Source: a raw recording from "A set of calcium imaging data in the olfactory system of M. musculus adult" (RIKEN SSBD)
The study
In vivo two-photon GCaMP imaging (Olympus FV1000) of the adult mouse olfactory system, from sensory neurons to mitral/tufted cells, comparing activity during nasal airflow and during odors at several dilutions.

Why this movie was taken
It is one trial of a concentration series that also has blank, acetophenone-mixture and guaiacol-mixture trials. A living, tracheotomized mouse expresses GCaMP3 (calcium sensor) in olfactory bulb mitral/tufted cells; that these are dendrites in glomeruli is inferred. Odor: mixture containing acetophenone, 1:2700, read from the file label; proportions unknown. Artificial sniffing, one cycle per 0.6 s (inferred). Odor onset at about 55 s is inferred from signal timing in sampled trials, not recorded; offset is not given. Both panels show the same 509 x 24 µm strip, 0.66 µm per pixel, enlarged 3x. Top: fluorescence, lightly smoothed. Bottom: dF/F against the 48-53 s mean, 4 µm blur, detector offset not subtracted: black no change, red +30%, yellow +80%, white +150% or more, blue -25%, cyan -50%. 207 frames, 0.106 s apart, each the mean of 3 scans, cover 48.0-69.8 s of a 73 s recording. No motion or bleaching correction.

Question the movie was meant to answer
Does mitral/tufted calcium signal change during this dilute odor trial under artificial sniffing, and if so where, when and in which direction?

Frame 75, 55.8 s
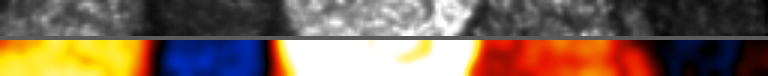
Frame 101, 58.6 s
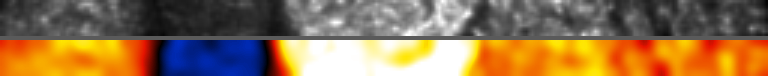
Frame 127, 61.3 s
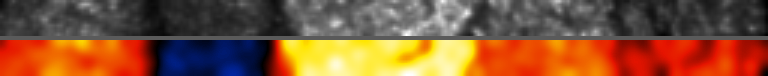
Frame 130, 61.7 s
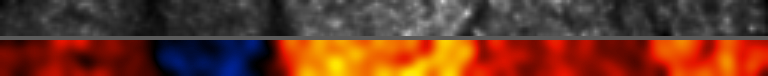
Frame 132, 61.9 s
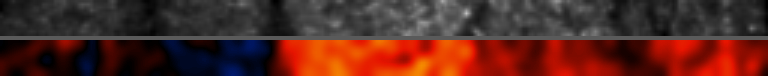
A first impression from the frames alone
One apparent glomerulus may contain two tuft zones whose ranking reverses after the odor. Seen: from 55.8 to 61.0 s the part of the opposite-end patch away from the center is more strongly excited, and the zone next to the center is weaker. From 62.7 to 64.7 s the zone next to the center becomes the brighter part. At 66.0, 66.6 and 67.3 s it stays above baseline while much of the remainder is at or below it. The notes treat the patch as one unit. Inference: this could be two abutting glomeruli, or tufts of different mitral/tufted cells in one glomerulus with different decay or after-discharge. A fixed difference in GCaMP3 level or F0 would not reverse the ranking. Light spilling over from the center is unlikely late on, because the center is itself near or below baseline by 66–67 s.

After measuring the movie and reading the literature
One smell-bulb patch holds two differently timed zones
In one living mouse, a patch of olfactory bulb that looks like one glomerulus (a unit where smell nerves meet output neurons) has a strip about 30 micrometres wide that, relative to its resting brightness, responds less than the rest of the patch during odor and more afterwards in 4 of 4 odor trials; why is not known.

A bulb patch about 95 um wide looks like one glomerulus. The reader saw its side next to the excited center rank below the rest in odor and above it afterwards. That is there. Zone A (about 30 um) matches the rest (B) at rest, is lower by 0.33 dF/F in odor and higher by 0.12, then 0.06, after it, against a pre-odor wobble of 0.03. By 68 s it is within that wobble.

It repeats in dF/F in 4 of 4 odor trials and not in the one blank. In raw change it repeats in 3 of 4: at guaiacol 1:100 A has no deficit in odor. The post/odor ratio steps at px 173-177 in 4 of 4, better than a gradient, where no dark gap lies.

Several results weaken a clean two-zone picture. Just across the border the odor deficit is small, and in guaiacol 1:100 it is reversed. B is uneven and its own halves change sign in the main trial and guaiacol 1:100. A lags B by about 15 ms in the sniff rhythm in 14 of 15 windows, but the patch's other margin lags as much, so this does not mark A.

The main rival is a fixed compressive gain: with a 20-30 ms lag, one curve of A on B explains 99% of A within each trial. Against it, small signals before odor have slope below 1 while post-odor A/B is 1.2 or more, and A/B at equal high B differs between trials, 0.76 to 1.0. I therefore keep two populations at about 70%, not more, and withdraw my earlier hysteresis argument, which rested on 0-3 frames per trial.

Center spill has the wrong sign in odor, and sideways shifts are too small. A hidden glomerulus in depth is possible: adding the far patch helps, but in only 2 of 4 held-out trials. Late focus drift in guaiacol 1:100 is possible.

What is seen is a repeatable reversal in one patch of one mouse. Whether it reflects two glomeruli, sister cells in one, or optics in depth is untested and needs a z-stack, labelled axons or sparse labelling. The source paper was not available. The nearest opened work reports functional microdomains in sensory-axon glomeruli; diversity among cells of one glomerulus is also known. What remains new is a border in mitral/tufted signal with a post-odor rank change: a modest lead, not a claim.

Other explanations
1. Fixed compressive gain in A (different expression or saturation), plus small lag: about 12%. For: R2 0.99 within each of 4 trials. Against: slopes and cross-trial ratios above. My earlier hysteresis argument is withdrawn as support: it used 0-3 onset frames per trial, and a 40-70 ms delay on a steep rise can produce it.
2. Out-of-plane light from a slower hidden glomerulus: about 12% as whole cause. Adding the far patch to B lifts pooled R2 from 0.937 to 0.956, but held-out fit improves in only 2 of 4 trials; center plus far improves 3 of 4. The far patch itself is about 90 um away.
3. Light from the bright center: about 2%. Wrong sign in odor; center near baseline late in 3 of 4 trials; in Gua 1:100 it stays near +150%, so spill may add to that trial's excess.
4. Motion or focus: about 3%. Sideways shift at most 0.15 bin in the main trial, 0.25 in Gua 1:100; a simulated 0.25-bin shift changes A/B by about 1.5% against observed -13% to +10%. Image correlation falls to 0.78-0.88 late in Gua 1:100, so focus drift there is possible; z shift cannot be measured.
5. Noise or color display: under 1%.

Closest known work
Nearest: PMC6265328 (opened). Sensory-axon glomeruli can hold contiguous functional microdomains found by clustering, in about 4.8% of glomeruli in OMP+/- and OMP+/+ mice and 24.7% in OMP-null, attributed to mixed receptor input. Same: contiguous sub-glomerular zones. Different: odor tuning in axons; here, time course in mitral/tufted dendrites, tuning barely tested.
PMC5890244 (opened): sister mitral/tufted cells differ in timing and sign; first-sniff spikes, no spatial zones.
PMC6597857 (opened): under artificial inhalation, cells of one glomerulus differ in timing; somata, few cells.
PMC8059884 (opened): persistence after odor varies between glomeruli, treated as units.
PMC5719977 (opened): cites Patterson 2013 on odor afterimage, which was not opened.
Left as new: only a spatial border in mitral/tufted signal across which post-odor rank differs from odor rank, in one patch.

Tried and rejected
As sole causes: center spill, sideways motion, resting-brightness difference, clipping. Withdrawn on review: hysteresis as proof of separate time courses, and the sniff lag as an independent mark of A, since both patch margins lag. Rejected as evidence either way: A-B correlation. Not rejected: compressive gain and a hidden out-of-plane glomerulus. One script failed partway; its phase test was rerun.
Could processing produce it? Movies average 3 scans and blur lightly; I averaged over the strip height and bins of about 2 um. Averaging over height did not make it: both halves reverse in 4 of 4. Blur would soften a border, not create a reversal. The strip is one optical plane 24 um high, so overlap in depth could. The 15 ms lag is below the 106 ms frame; a roughly 35 ms scan runs over the whole field, so scan order is unlikely to give it across about 25 columns (inference). The excerpt stops at 69.8 s, so the end of the post-odor phase is unseen.

